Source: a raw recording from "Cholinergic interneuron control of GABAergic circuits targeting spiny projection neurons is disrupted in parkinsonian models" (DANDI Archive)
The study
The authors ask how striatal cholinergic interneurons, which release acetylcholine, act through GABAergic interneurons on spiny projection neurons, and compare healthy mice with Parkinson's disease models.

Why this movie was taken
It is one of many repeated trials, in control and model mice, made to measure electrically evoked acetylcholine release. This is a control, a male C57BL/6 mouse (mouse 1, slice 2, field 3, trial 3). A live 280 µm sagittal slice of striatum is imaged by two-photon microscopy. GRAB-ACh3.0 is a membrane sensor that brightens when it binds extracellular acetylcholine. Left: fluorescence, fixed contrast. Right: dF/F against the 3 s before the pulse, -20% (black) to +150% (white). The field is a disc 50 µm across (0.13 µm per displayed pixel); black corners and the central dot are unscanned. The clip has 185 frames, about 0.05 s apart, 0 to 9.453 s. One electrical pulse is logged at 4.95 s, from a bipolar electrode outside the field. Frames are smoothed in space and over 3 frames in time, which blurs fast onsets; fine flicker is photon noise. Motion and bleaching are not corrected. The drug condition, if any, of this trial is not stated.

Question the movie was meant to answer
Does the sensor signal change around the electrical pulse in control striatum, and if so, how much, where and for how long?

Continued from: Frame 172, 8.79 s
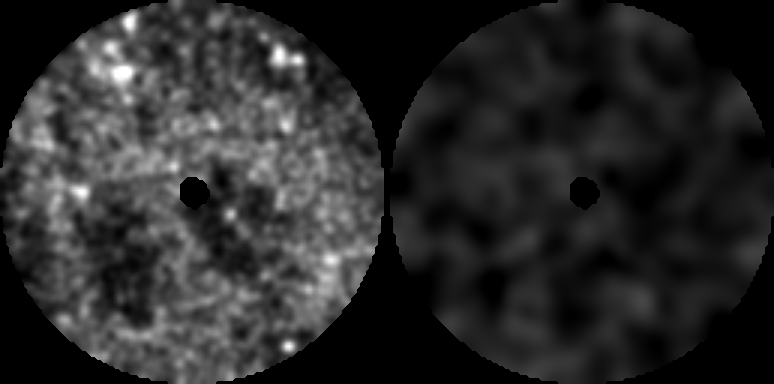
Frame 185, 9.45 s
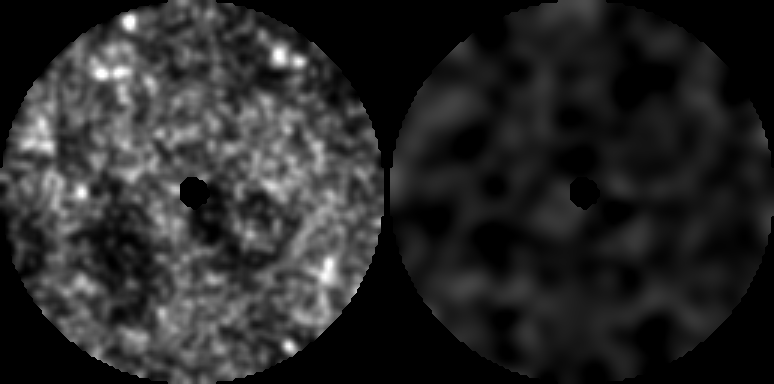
The striatal neuropil ends the trial at rest, 4.5 s after the pulse. Weak dF/F rises and dips keep changing place between 8.79 and 9.45 s, and the field mean reaches about 5% below its pre-pulse level. Together with the early dimming, the sensor has lost some 12% of its starting signal, probably by bleaching; a slow fall in tonic acetylcholine cannot be separated from it. The stronger mottling at 9.45 s is probably noise, since the last frame has fewer neighbours to average with.

The dark crescent below the ring right of centre shows again at 8.99-9.14 s and the nested outline at 9.45 s. Their constancy fits a real structure, perhaps one cell body, although a small profile beside a curved vessel or adjoining processes remain possible. A thin line beside its lower right could be a neurite.

For this control trial, then, the pulse evoked a weak acetylcholine signal: about 5% averaged over the field, strongest and patchy near the centre, and over within about half a second. Other control trials respond several times more, so this one probably reflects weak recruitment, depressed release or an unstated drug, more than a lack of releasable acetylcholine in control striatum. Other trials in this field, or a stronger pulse, could help separate them.

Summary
Striatal cholinergic interneurons are few, but their dense axons supply acetylcholine across the neuropil. In other work, acetylcholinesterase and diffusion clear it and muscarinic autoreceptors limit its release, while nicotinic receptors on GABAergic interneurons relay the signal to spiny projection neurons. GRAB-ACh3.0 on local membranes brightens when acetylcholine surges and dims over a few tenths of a second.

Before the pulse the neuropil was quiet. The whole field dimmed from about 7-9% above its reference to near zero by 2 s, as other control trials also do, probably through bleaching. Weak local patches behaved like photon noise. At the pulse (4.95 s) the field brightened: the mean reached 4% at 4.98 s, peaked near 5% at 5.14 s and was back to baseline by about 5.5 s. The response was strongest and patchy near the centre of the field. Afterwards the neuropil rested, losing about 0.5% per second, with no clear dip or rebound and one doubtful brightening of about 3% above trend at 8.22 s. The tissue did not move measurably; flickering outlines of cells and processes were photon noise.

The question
Yes, the sensor signal changes around the pulse, but weakly. How much: about 5% averaged over the field, some eight times the pre-pulse scatter of the mean, and nearly 40% for a moment in one patch beside the central sensor-poor gap. Where: about 10% within 9 µm of the centre, 5% at 9-17 µm and under 2% farther out, in a loose band above and below the centre; the largest sensor-poor gap did not respond. How long: about half a second, halved by roughly 0.15 s after the peak. By eye the response is easily missed, because noise in each small patch exceeds it.

Four other control trials peak at 25-80%, one or two frames after the pulse, so this trial lies at the weak end. It does not show what control striatum generally does, nor why it was weak: few axons may have been recruited, release may have been depressed, or a drug may have acted partly. A complete block of firing or of the sensor is unlikely.

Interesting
First, the response is local. In the strong control trials the edge of the field responds nearly as much as the centre, whereas here most of it lies within about 17 µm. A few recruited axons could explain this; in other slices, recruitment of cholinergic neuropil falls off over about 200 µm from a bipolar electrode (PMC10611775). Confidence is high that a response occurred, moderate about its shape, low about the cause. Averaging trials and stepping the stimulus strength would test it.

Second, no clear spontaneous acetylcholine transient stands out, but the field brightened together by about 3% above trend at 8.12-8.27 s. It could be several axons firing together, laser fluctuation or chance. Confidence is low. Long recordings without stimulation, with and without a sodium-channel blocker, would tell.

Third, the ring right of centre, with a dark crescent and a fixed intense point on its rim, persists through the whole trial. It could be one cell body with sensor at its surface and around its nucleus, or a small profile beside a curved vessel. Intracellular sensor would add fluorescence that cannot report extracellular acetylcholine, diluting dF/F. Confidence is high that it persists, low about identity. A z-stack with nuclear and vessel dyes would test it.

